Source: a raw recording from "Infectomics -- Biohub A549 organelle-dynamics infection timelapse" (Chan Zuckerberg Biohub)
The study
Live A549 human lung adenocarcinoma cells carrying fluorescent reporters are filmed by light-sheet fluorescence and label-free microscopy, with or without virus. With this marker the archive holds 45 dengue fields (five wells) and 9 uninfected control fields (one well).

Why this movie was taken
It is one field of that collection, made to follow organelle and reporter dynamics during infection; it was not chosen for what it shows and may be uneventful. Dengue virus was used at MOI 5. Left panel: fluorescence, green = G3BP1 (cytosolic; gathers in stress granules), magenta = pAL40, a viral infection reporter. From general knowledge, not the record, flavivirus sensors of this kind are anchored in the endoplasmic reticulum and enter the nucleus if cut by the viral protease. Right panel: label-free phase of the same field, one plane. 67 frames, 30 min apart, from 5 h to 38 h after infection; 0.227 µm per pixel. Fluorescence is a projection that may not span the whole cell depth, shown with gamma 0.7 and fixed contrast; the brightest parts can saturate. Bleaching, drift and focus are uncorrected.

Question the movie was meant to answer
Do the distribution and brightness of G3BP1 and the infection reporter, and the cells' shape and number, change over this period, and if so when and in which cells?

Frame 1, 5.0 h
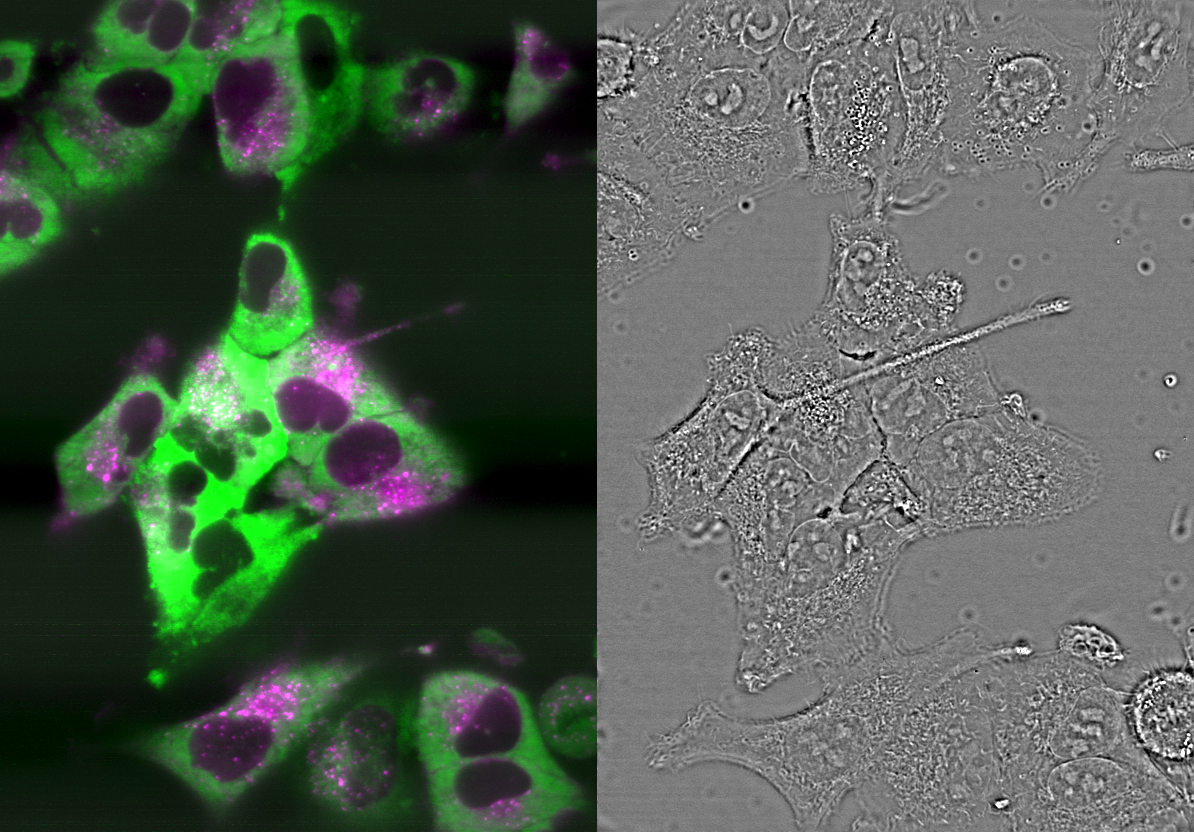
These A549 lung epithelial cells grow in small islands, and each carries two readouts of its encounter with dengue virus. G3BP1 is an RNA-binding protein that normally stays dissolved in the cytosol; when translation initiation stalls, it condenses with untranslated mRNA into stress granules. Dengue translates and copies its RNA at ER membranes, and work elsewhere shows that flaviviruses often suppress these granules. The pAL40 sensor is probably ER-anchored until the viral NS2B-NS3 protease cuts it, sending its fluorescent part into the nucleus. The film can therefore test whether and when each cell makes active protease, and whether it mounts a stress response or dies.

At 5 h, the cells look largely unstressed: G3BP1 is smooth through the cytoplasm and excluded from nuclei, without clear stress granules, although saturation could hide some in the brightest cells. Its level differs greatly between neighbours, probably from uneven transgene expression. The central bright cytoplasm surrounds several lobed nuclear profiles, suggesting multinucleate or overlapping cells. pAL40 lies mostly in juxtanuclear puncta, perhaps in Golgi or lysosomal compartments, with only a faint nuclear haze in some cells. That haze could be baseline leakage or out-of-focus light, so it does not establish cleavage. Most cells are spread and attached, with distinct nucleoli; one at the island's edge is rounded, either dividing or detaching.

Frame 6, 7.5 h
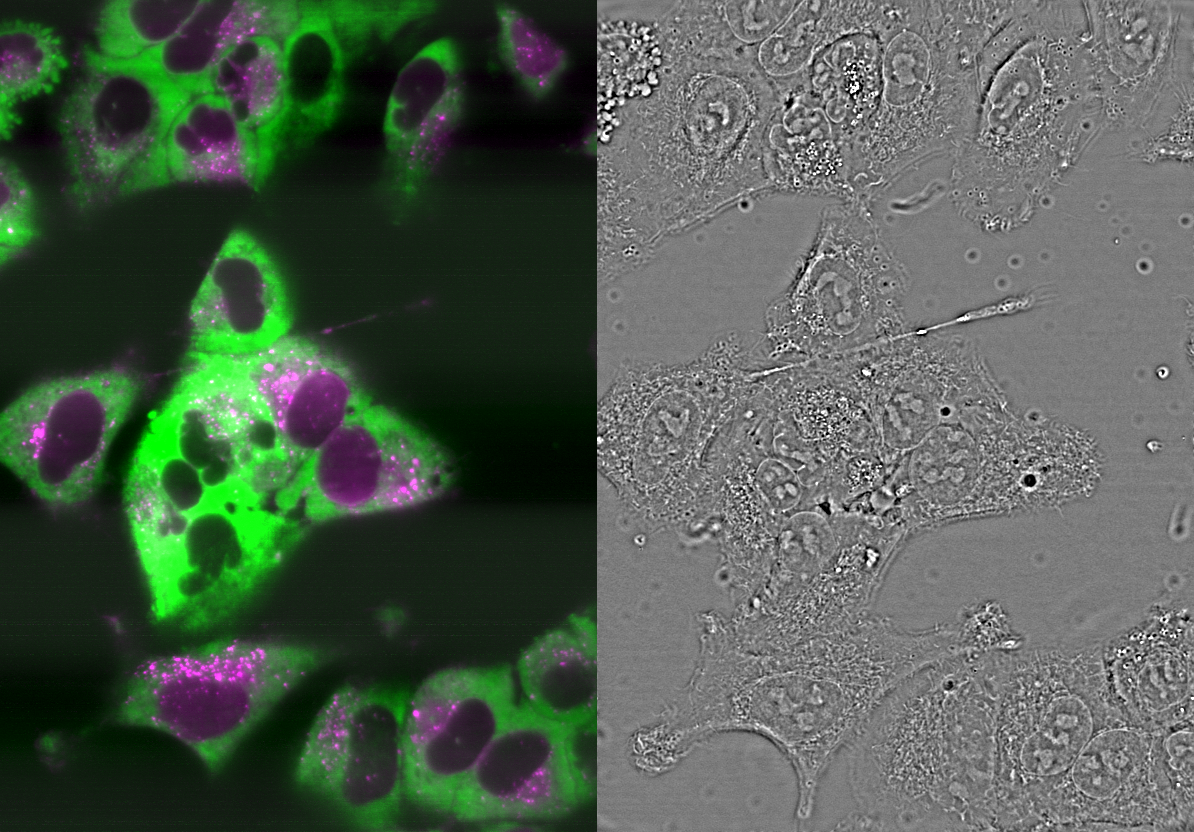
Dengue has not visibly stopped these cells from cycling: in the upper island, one A549 cell completes mitosis. It rounds by 5.5 h and loses its dark nuclear outline as G3BP1 and pAL40 mix through it, as expected after nuclear-envelope breakdown. By 6 h it is two blebbing daughters, and by 7.5 h both have flattened and rebuilt lobed nuclei that exclude G3BP1. The rounded cell noted at 5 h also appears to have split and respread, so it was probably dividing rather than detaching. A cell at the upper edge of the field has blebbed for about two hours, longer than those daughters did. Single uninfected A549 cells in the control well also bleb for hours, so this is not by itself a sign of infection or death.

The cell left of the central island crawls free, its long process thinning to a strand. G3BP1 stays diffuse, without convincing stress granules. Nuclear pAL40 looks slightly stronger in a few cells, but puncta still dominate, so protease cleavage remains unproven.

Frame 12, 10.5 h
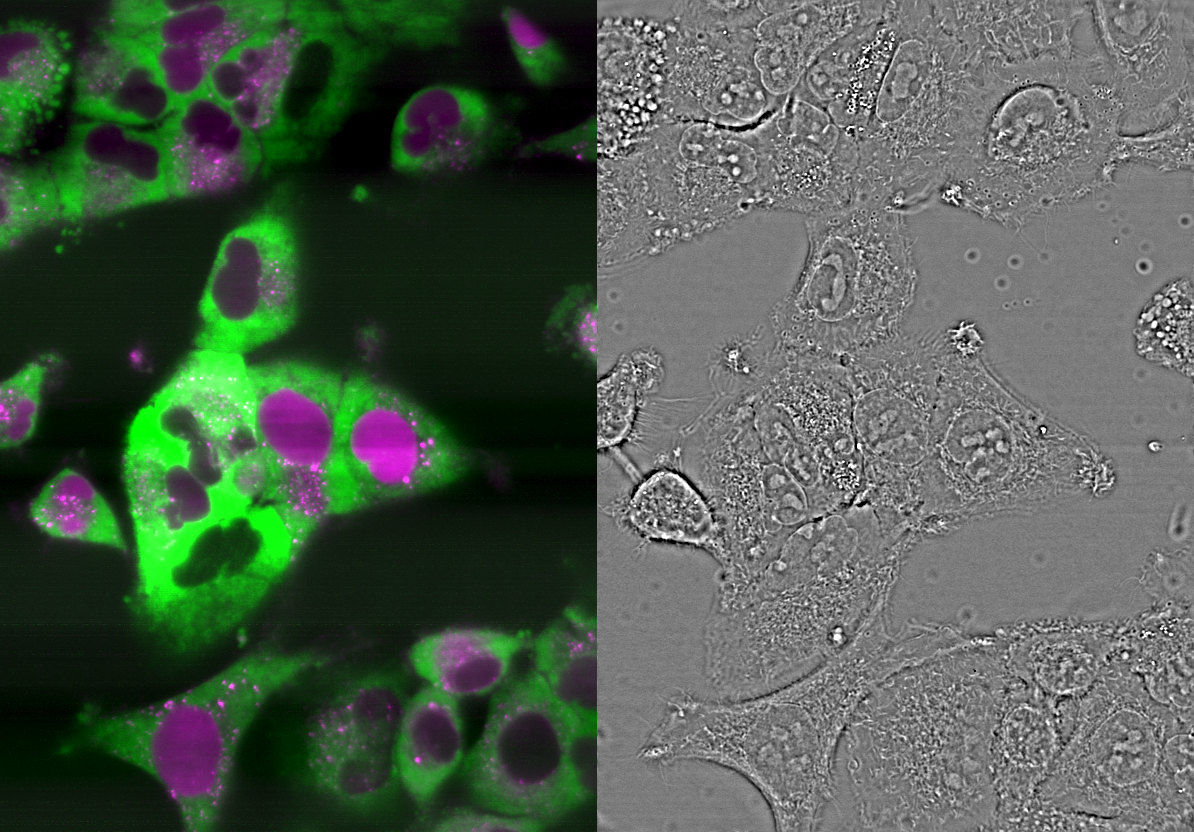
The viral protease has probably become active in a subset of cells. In two neighbours on the free side of the central island, nuclear pAL40 climbs steadily from 8.5 h, and the outer nucleus is about four times brighter at 10.5 h than at 8 h; the spread cell below the island follows more slowly. None of them rounds or loses its nuclear outline, so mitotic mixing cannot explain the rise. Their cytoplasmic puncta thin out meanwhile, as expected if cleaved sensor is imported. In uninfected control fields nuclei rarely rise above their cytoplasm, which argues against slow reporter accumulation in all cells. Nearby nuclei, including those in the G3BP1-rich cytoplasm, stay much darker, suggesting uneven infection or uneven timing.

Division continues: the cell beside the island, one in the lower group and one in the upper island each round and split between 9 and 10 h, then respread. The nuclear pAL40 in some of these daughters is ambiguous, because it could have been trapped as envelopes reformed. G3BP1 remains diffuse even in the pAL40-positive cells, so no stress granules accompany the signal. The cell at the upper edge is still blebbed but attached.

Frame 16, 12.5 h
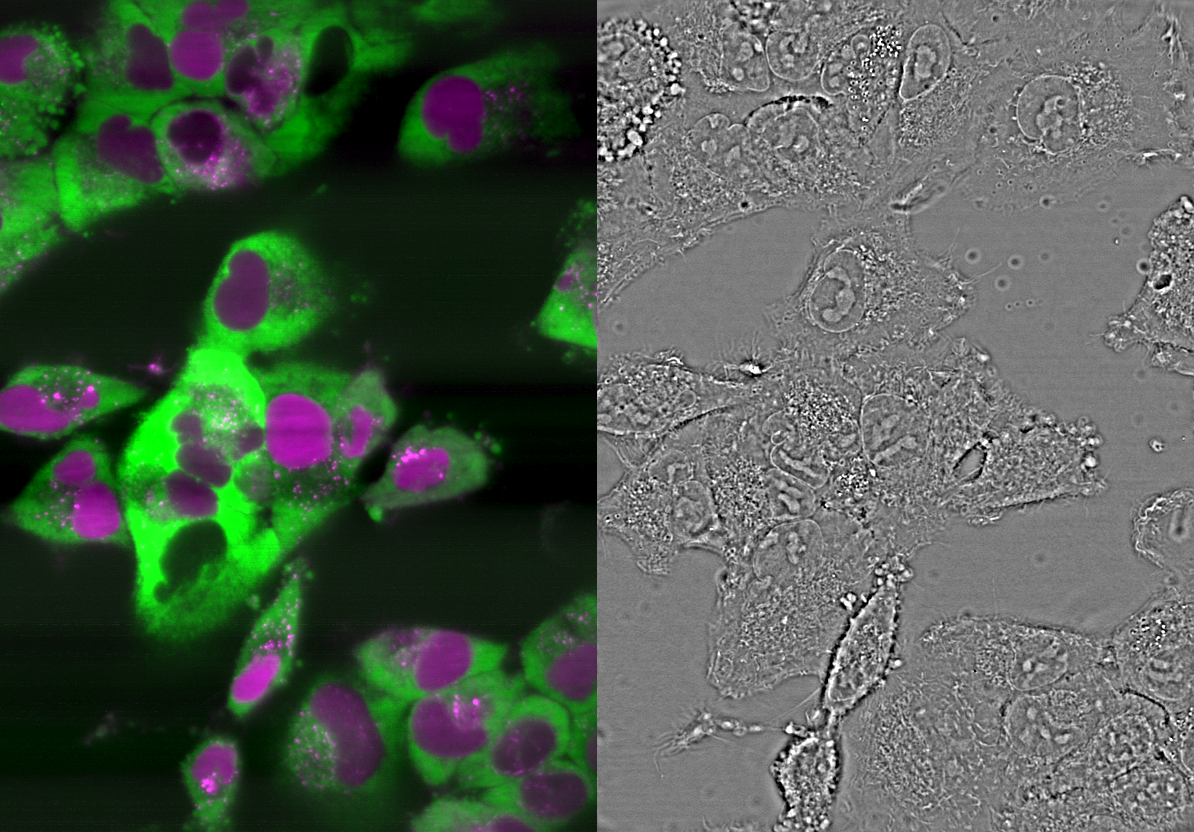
Cells with pAL40-filled nuclei are still dividing, so whatever fills them has not blocked mitosis. The spread cell below the central island loses its nuclear outline by 11.5 h, and the outer cell of the bright pair does so by 12 h. Both round up, and pAL40 spreads diffusely through them, so the nuclear pool is largely soluble rather than tightly chromatin-bound. By 12.5 h each has become two daughters with pAL40 concentrated in rebuilt nuclei, probably through renewed import. A cell in the lower group also divides.

Division does not argue against protease cleavage: it only redistributes a pool that had already become soluble, and uninfected control daughters rebuild nuclei that stay pAL40-dark. Interphase cells also keep filling. The isolated cell at upper right and the cell above the central island both brighten in the nucleus without rounding, which fits cleavage spreading through the population. The large nucleus in the lower part of the G3BP1-rich region stays dark. G3BP1 shows no convincing stress granules.

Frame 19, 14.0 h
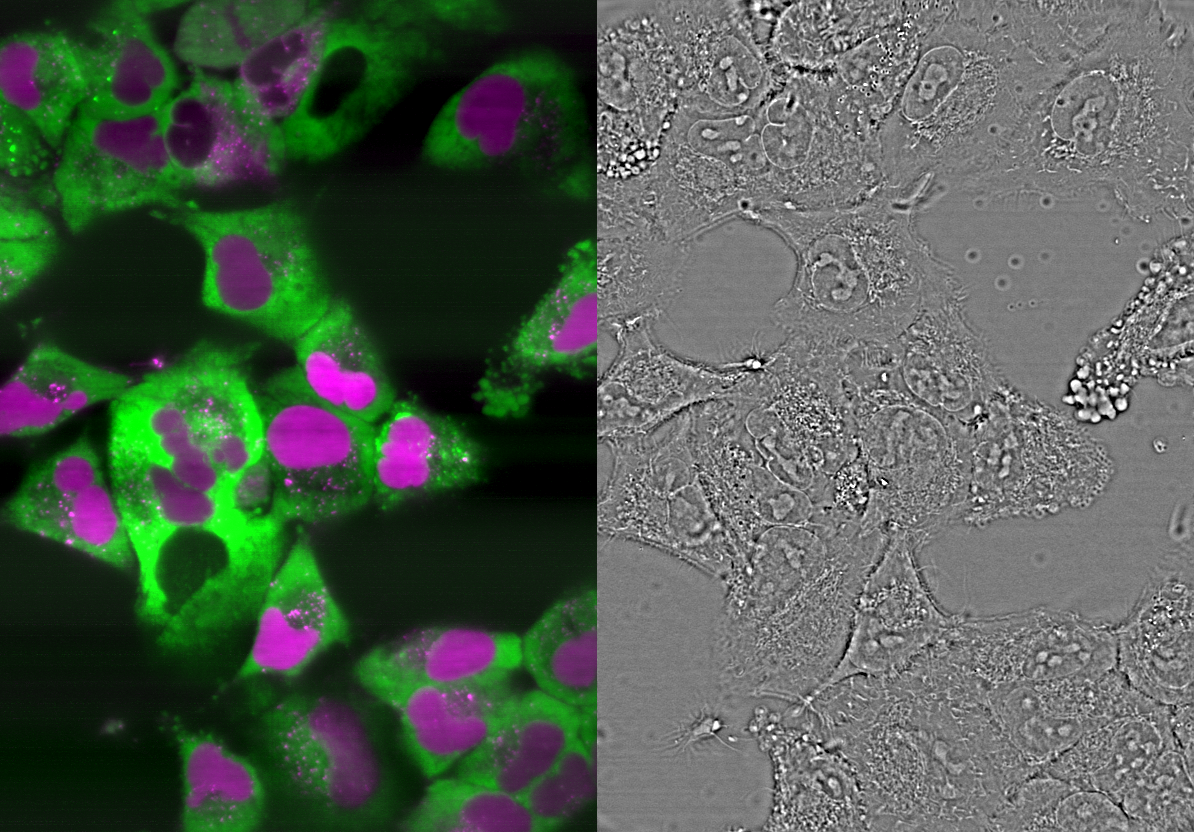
The newly divided A549 cells have reclaimed pAL40 into their nuclei within about an hour of division. At 12.5 h, both daughters of the outer bright cell still have a mixed G3BP1 and pAL40 haze in their cytoplasm. By 13 to 14 h that haze has cleared, and their larger, lobed nuclei are strongly filled. Re-import of the pool released in mitosis probably explains most of this; new cleavage could add to it. The daughters below the island also refill and respread, the upper one more brightly.

The interphase neighbour stays bright without dividing, while the large nucleus in the G3BP1-rich region stays dark, so the reporter's response remains cell-specific. In the upper island, a cell with a pAL40-filled nucleus has rounded and mixed its contents by 14 h, probably entering mitosis.

The first candidate stress granules appear. A weakly pAL40-positive cell in the upper island carries a few compact G3BP1 foci from 13 h, and by 14 h the right-hand, outer daughter of the bright pair holds many small foci in its cytoplasm and larger patches beside its nucleus. The G3BP1 knobs of the right-edge cell, which blebs prominently by 14 h, are instead surface blebs, from motility or injury.

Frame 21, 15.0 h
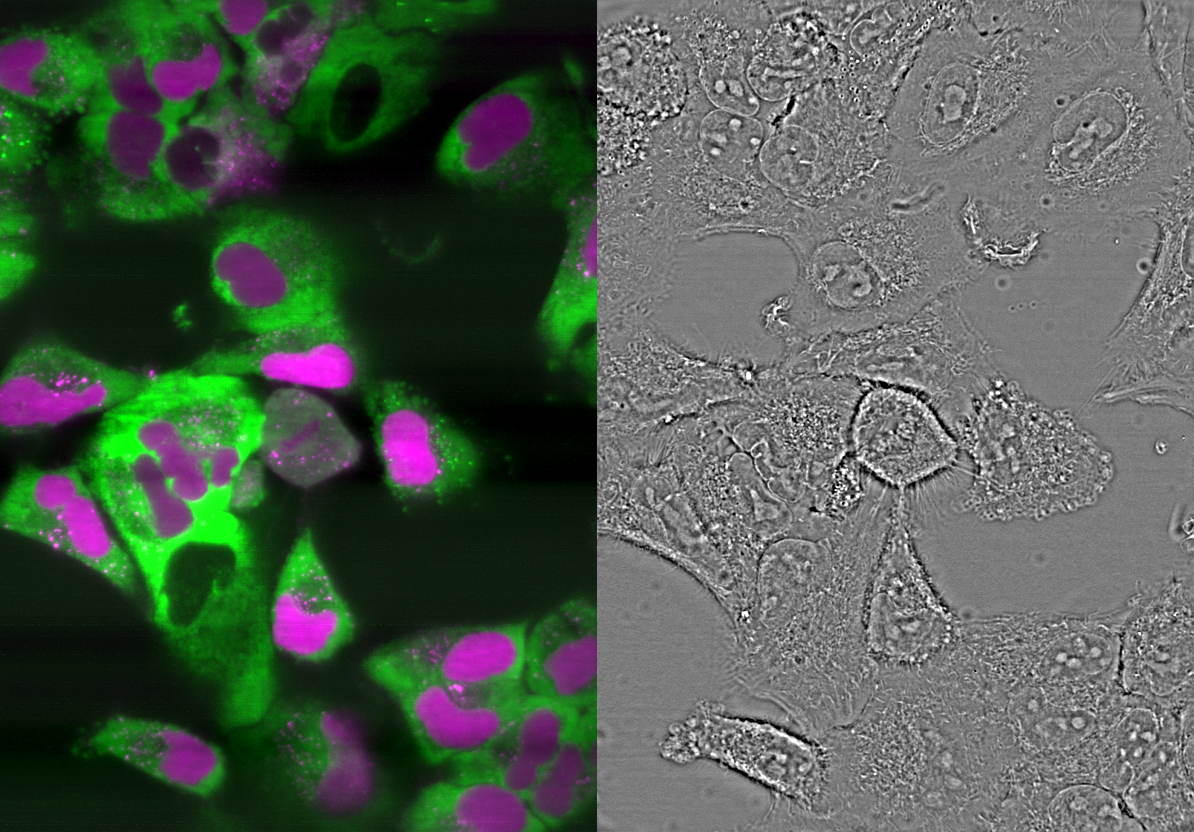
The last of the three early-bright cells now enters mitosis, carrying its soluble pAL40 with it. Its nucleus is still intact and pAL40-filled at 14.5 h. By 15 h the cell has rounded on retraction fibres, its soluble pAL40 has mixed with G3BP1, and its chromosomes form a metaphase plate, seen as a bar that excludes G3BP1. This does not undo the protease case: the cell above the central island and the isolated cell at upper right have roughly tripled or quadrupled their nuclear pAL40 since about 7 h without dividing, whereas uninfected nuclei stay dark. The pAL40 puncta persist through the mixing, consistent with a separate membrane-bound pool.

In the upper island, the cell rounded at 14 h has divided, and its daughters' nuclei refill with pAL40 by 15 h. The right-edge cell has lost its blebs and respread by 14.5 h, favouring motility over death. In the outer daughter, G3BP1 patches brighten beside the nucleus at 14.5 h and then disperse, leaving discrete cytoplasmic foci at 15 h. They lie inside the cell, so short-lived stress granules fit better than a protrusion. The large nucleus in the G3BP1-rich region stays dark.

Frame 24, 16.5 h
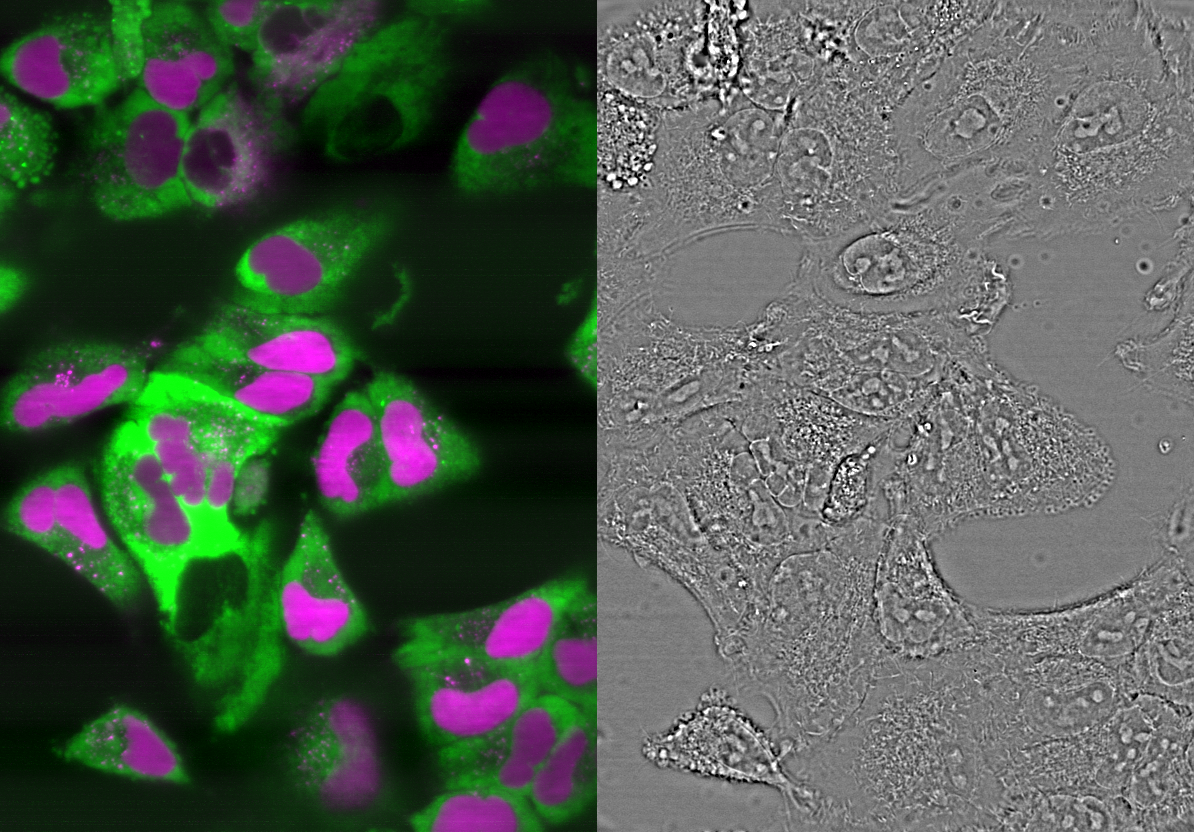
The cell in metaphase at 15 h finishes dividing, and its daughters recapture pAL40 almost at once. By 15.5 h the two have separated, one settling beneath the bright upper neighbour and the other beside the outer cell, and both have strongly filled nuclei. Between one frame and the next, pAL40 has gone from mixed through the cell to nuclear, so import through the rebuilt envelopes is faster than the hour I estimated for the earlier daughters. So quick a return points to reuse of the pre-existing soluble pool rather than new protease cleavage. Over the next hour the nuclei enlarge, one curving around a juxtanuclear region, as the daughters respread.

In the upper island, a heavily blebbed, G3BP1-containing body without an obvious pAL40-filled nucleus appears among the cells at 16 h and elongates by 16.5 h; it may be an injured or migrating cell. A left-edge cell remains blebbed but attached; uninfected cells can bleb for hours too, so this need not mean injury. The outer daughter keeps only a few small G3BP1 foci, so its probable granules are dissolving. The large nucleus in the G3BP1-rich region stays dark.

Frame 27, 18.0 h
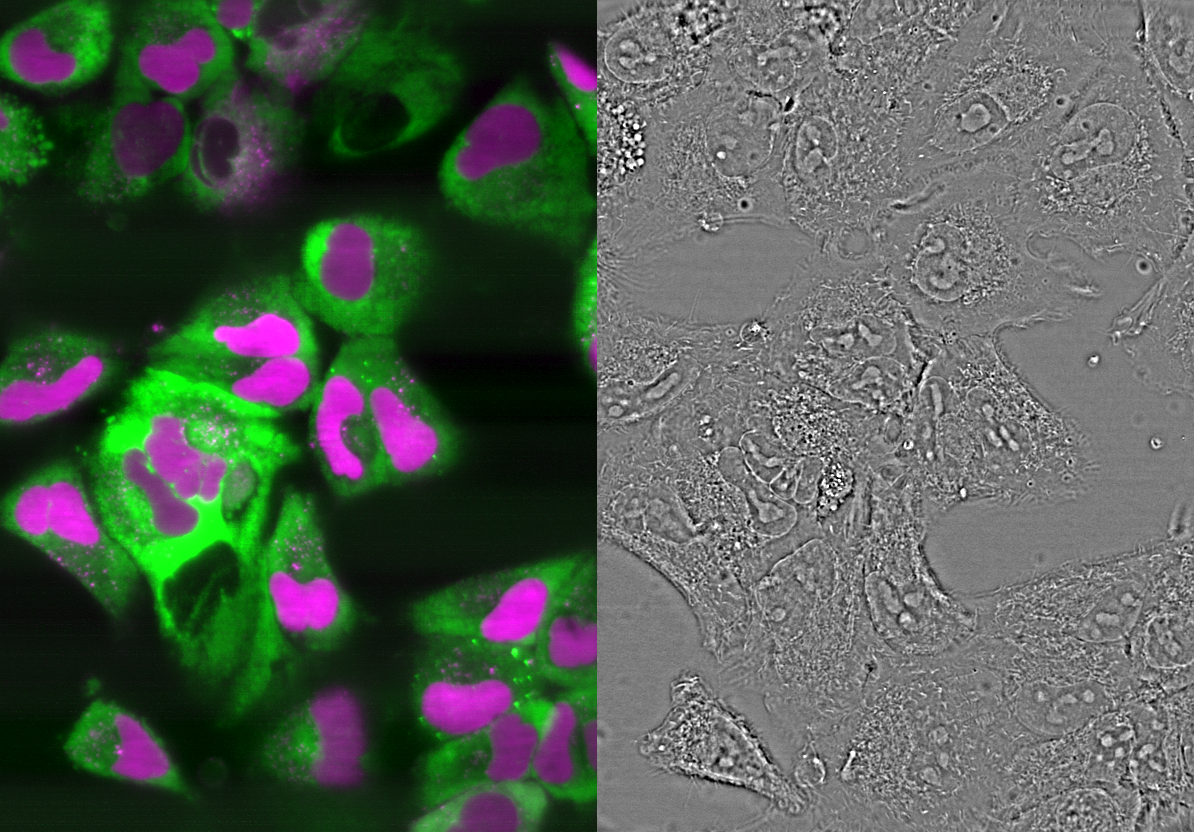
Most of these A549 cells stay in interphase and keep their pAL40 in the nucleus, while one cell at the lower edge abruptly loses that separation. At 18 h its cytoplasm gains pAL40 and its nucleus dims, yet the nuclear outline remains. The envelope is probably becoming leaky, either at the onset of mitosis or after a rupture. Rounding next would favour mitosis.

Just above it, several bright G3BP1 spots appear at 18 h among the lower-group cells. A few small ones also show in the outer daughter pair from 17.5 h, in the family whose outer cell formed foci at 14 to 15 h. These are renewed stress-granule candidates, but they are sparse, and those in the lower group could be surface blebs at a cell border.

The cell above the central island migrates toward the outer pair, throwing out a G3BP1-containing ruffle at 16.5 and 17.5 h and reaching them by 18 h. Adhesive movement therefore continues. The large nucleus below the G3BP1-rich cytoplasm stays dark, and the left-edge cell still blebs.

